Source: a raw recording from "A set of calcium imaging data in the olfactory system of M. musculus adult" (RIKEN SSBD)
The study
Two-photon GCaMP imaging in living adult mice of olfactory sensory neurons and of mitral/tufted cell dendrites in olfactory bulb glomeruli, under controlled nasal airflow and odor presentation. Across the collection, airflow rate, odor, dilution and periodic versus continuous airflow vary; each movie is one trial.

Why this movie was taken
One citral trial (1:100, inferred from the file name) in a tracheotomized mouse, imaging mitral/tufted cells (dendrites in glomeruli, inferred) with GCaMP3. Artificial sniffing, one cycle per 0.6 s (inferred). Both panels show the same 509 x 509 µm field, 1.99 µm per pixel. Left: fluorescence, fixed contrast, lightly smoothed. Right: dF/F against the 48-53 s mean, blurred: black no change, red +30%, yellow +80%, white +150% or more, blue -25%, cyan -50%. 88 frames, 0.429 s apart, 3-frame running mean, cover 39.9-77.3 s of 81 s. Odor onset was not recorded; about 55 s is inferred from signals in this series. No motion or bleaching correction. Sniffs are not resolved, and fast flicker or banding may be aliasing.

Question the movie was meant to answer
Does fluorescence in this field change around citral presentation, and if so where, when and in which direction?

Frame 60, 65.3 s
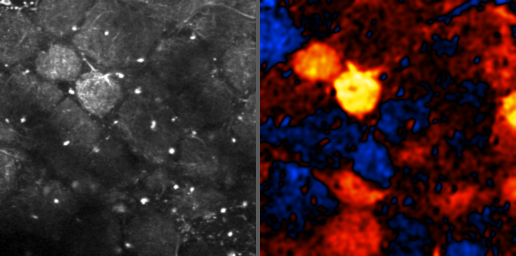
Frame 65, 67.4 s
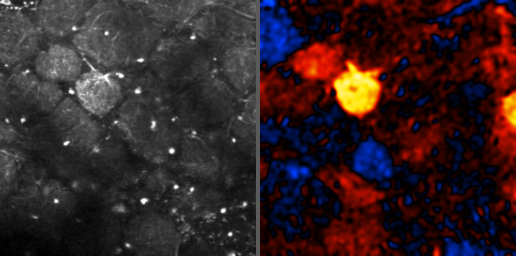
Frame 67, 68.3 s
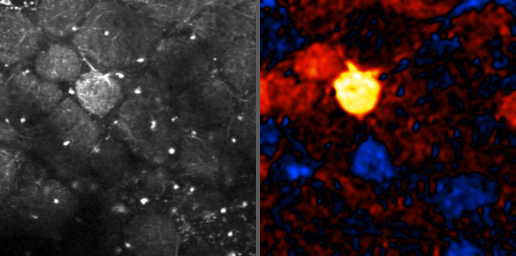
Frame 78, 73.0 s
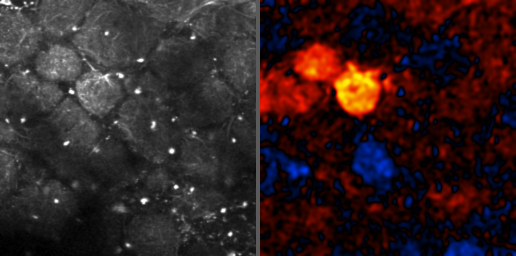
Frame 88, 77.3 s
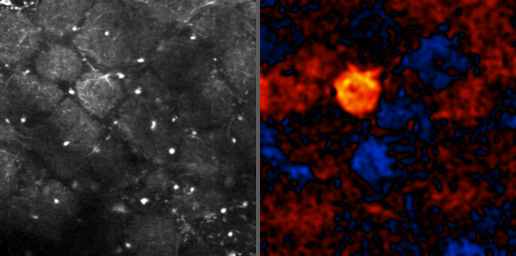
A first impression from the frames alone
Strongest citral glomerulus gains calcium as the rest of the network shuts off, then stays active for about 9 s. Frames: between 67.4 and 68.3 s most excitation and suppression collapse, but this glomerulus rises from about +85% to above +100%. It then runs down slowly to about +45% at 77.3 s. Established: GCaMP3 clears much faster than this, so calcium entry probably continues. Inference: release from inhibition when odor ends, on top of prolonged firing of high-affinity sensory neurons or trapped citral. A single glomerulus combining sustained, offset-gain and after-discharge phases would carry odor history beyond the stimulus.

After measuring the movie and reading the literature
One smell-map unit brightens as odor ends
In one trial of one mouse, 1 of 12 regions excited by the lemon-like odor citral brightened again when the odor apparently ended, while 9 of the 12 dimmed, and it was still well above its starting level about ten seconds later.

What cannot be tested comes first: this is one trial, with no odor, valve or airflow trace and no second movie. The end of the odor, near 67.4 s, is inferred from the whole field changing together.

At that moment, 1 of 12 segmented excited regions gains signal, 9 of 12 fall, and 2 were already below baseline. Among the 5 still clearly raised, 1 gains and 4 fall. The exception is the lower glomerulus of the touching central pair. It peaks at +148% or more (clipped), fades to +70% by 67.0 s, climbs to +107% by 69 s, and runs down to +43% in the last frame. Its attached fibre does the same.

The event is real in the pixels. The step, +0.29, is nearly five times the largest baseline excursion of the same measure, and every pixel in the disk rises. Image shift shows no jump and bright spots hold steady. The surrounding ring barely changes. The original fluorescence panel agrees. The three-frame mean blurs timing but cannot create a rise this long; the excerpt only hides the end of the tail.

The first reader overstated its isolation. Smaller gains appear in weakly responding areas, 64 of 970 blocks, including the left glomeruli, which stay raised. The touching upper glomerulus keeps +20 to +40%, and one suppressed glomerulus never recovers.

Two things can be concluded. Indicator clearance alone does not explain the tail: right and bottom glomeruli are back at baseline within about two seconds, although the lower-middle one is slower. And signal rises here while most driven regions fall, so a general increase in odor or airflow is unlikely.

The mechanism is untested. A high-affinity input recovering from a too-strong dose, with residual citral feeding the tail, is my best guess. Against it, other glomeruli fade just as much during odor without rebounding, and silencing of receptor neurons was shown mainly without OMP. Release from bulbar inhibition is nearly as likely: one suppressed glomerulus recovers at about this time, but another does not. Half-changes, 67.15-68.03 s, are too close to order.

The nearest paper I opened, PMC13066794, shows glomerular activity lasting seconds after odor end, mainly as an inverted pattern. Slow glutamate decay and responses to concentration decrements are also known. What is left is an upward step in one strongly ON glomerulus. The source paper and two likely nearer precedents could not be read, so that absence is weak. I class it as a new case of a known kind.

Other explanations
(a) Release from bulbar inhibition at odor end, about 32%. For: the top-left suppressed glomerulus recovers (-0.19 -> -0.03) and many weakly responding or suppressed blocks gain together (64 of 970). Against: the lower-middle suppressed glomerulus stays at -0.16; the top-left one departs from trend at 68.2 s, after this glomerulus at 67.4 s (half-changes 67.95 and 67.76 s), a difference not resolved; it does not by itself supply the drive for the tail.
(b) Intrinsic persistent mitral/tufted discharge on fading input, about 10%. For: 'Odor-induced persistent discharge of mitral cells' is a published title (reference only). Against: it needs a separate cause for the step upward.
(c) Airflow change or second odor pulse when the valve switched, about 8%. For: airflow varies in this collection and there is no trace. Against: 9 of 12 excited regions fall at that moment.
(d) Imaging or processing artefact, about 5%. For: sniffs are not resolved, residual fluctuations of about 0.03 exist, and the movie is uncorrected, averaged and an excerpt. Against: flat registration, bright spots and ring, agreement of both panels, and a rise spanning more frames than one averaged outlier could.

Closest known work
Nearest opened: PMC13066794, mitral/tufted glomerular dendrites imaged in awake mice. Same: odor-specific activity lasts seconds after odor end and glomeruli differ at offset. Differs: the population OFF pattern is inverted relative to ON; here a strongly ON glomerulus steps up at offset. That step is what is left as new, in one glomerulus.
PMC8059884 (opened): glutamate input to mitral/tufted dendrites. Same: some 'prolonged increases that returned slowly to baseline after odorant offset'; concentration changes the dynamics. Differs: no upward step in the passages read.
PMC6397952 (opened): some mitral/tufted cells respond to concentration decrements. Differs: spikes, sniff-to-sniff steps, no long tail.
PMC7198493 (opened): depolarization silences receptor neurons, mainly OMP knock-outs. Candidate mechanism only.
PMC6175855 (opened): laser-driven glomerulus; neuropil signal ends in about 0.46 s, a few mitral signals outlast the light.
PMC3610170 (opened): sniff bursts can give apparent offset responses in awake mice; here sniffing is artificial (inferred).
Not readable: Patterson et al. 2013 'odor afterimage' (PMC3761593) and Matsumoto et al. 2009 'persistent discharge' (title only), likely nearer precedents.

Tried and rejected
Rejected as explanations: lateral motion and focus change (registration and bright spots; a focus change confined to this glomerulus is not excluded by spots, but ring and fibre argue against it); spill-over; display scaling (left panel agrees; no clipping at 69 s); indicator clearance alone (right and bottom glomeruli, off tau 0.74 and 0.40 s). The lower-middle region decayed more slowly in the same fit (2.87 s), so neighbour decay is not uniformly under 1 s.
Averaging and excerpting: a 3-frame mean blurs timing and could spread one outlier over 3 frames at constant height, but the signal stays above +90% for about 6 consecutive frames and the recovered 3-frame differences are positive for five steps, then negative. The excerpt ends at 77.3 s, so the tail's end is unknown. The display ceiling hides the true onset peak.
Attempted and not useful: ordering events by half-change (too close for the frame rate). The touching pair's residuals are anticorrelated (r about -0.54) but may be aliasing. Two paper ids were wrong or unavailable.

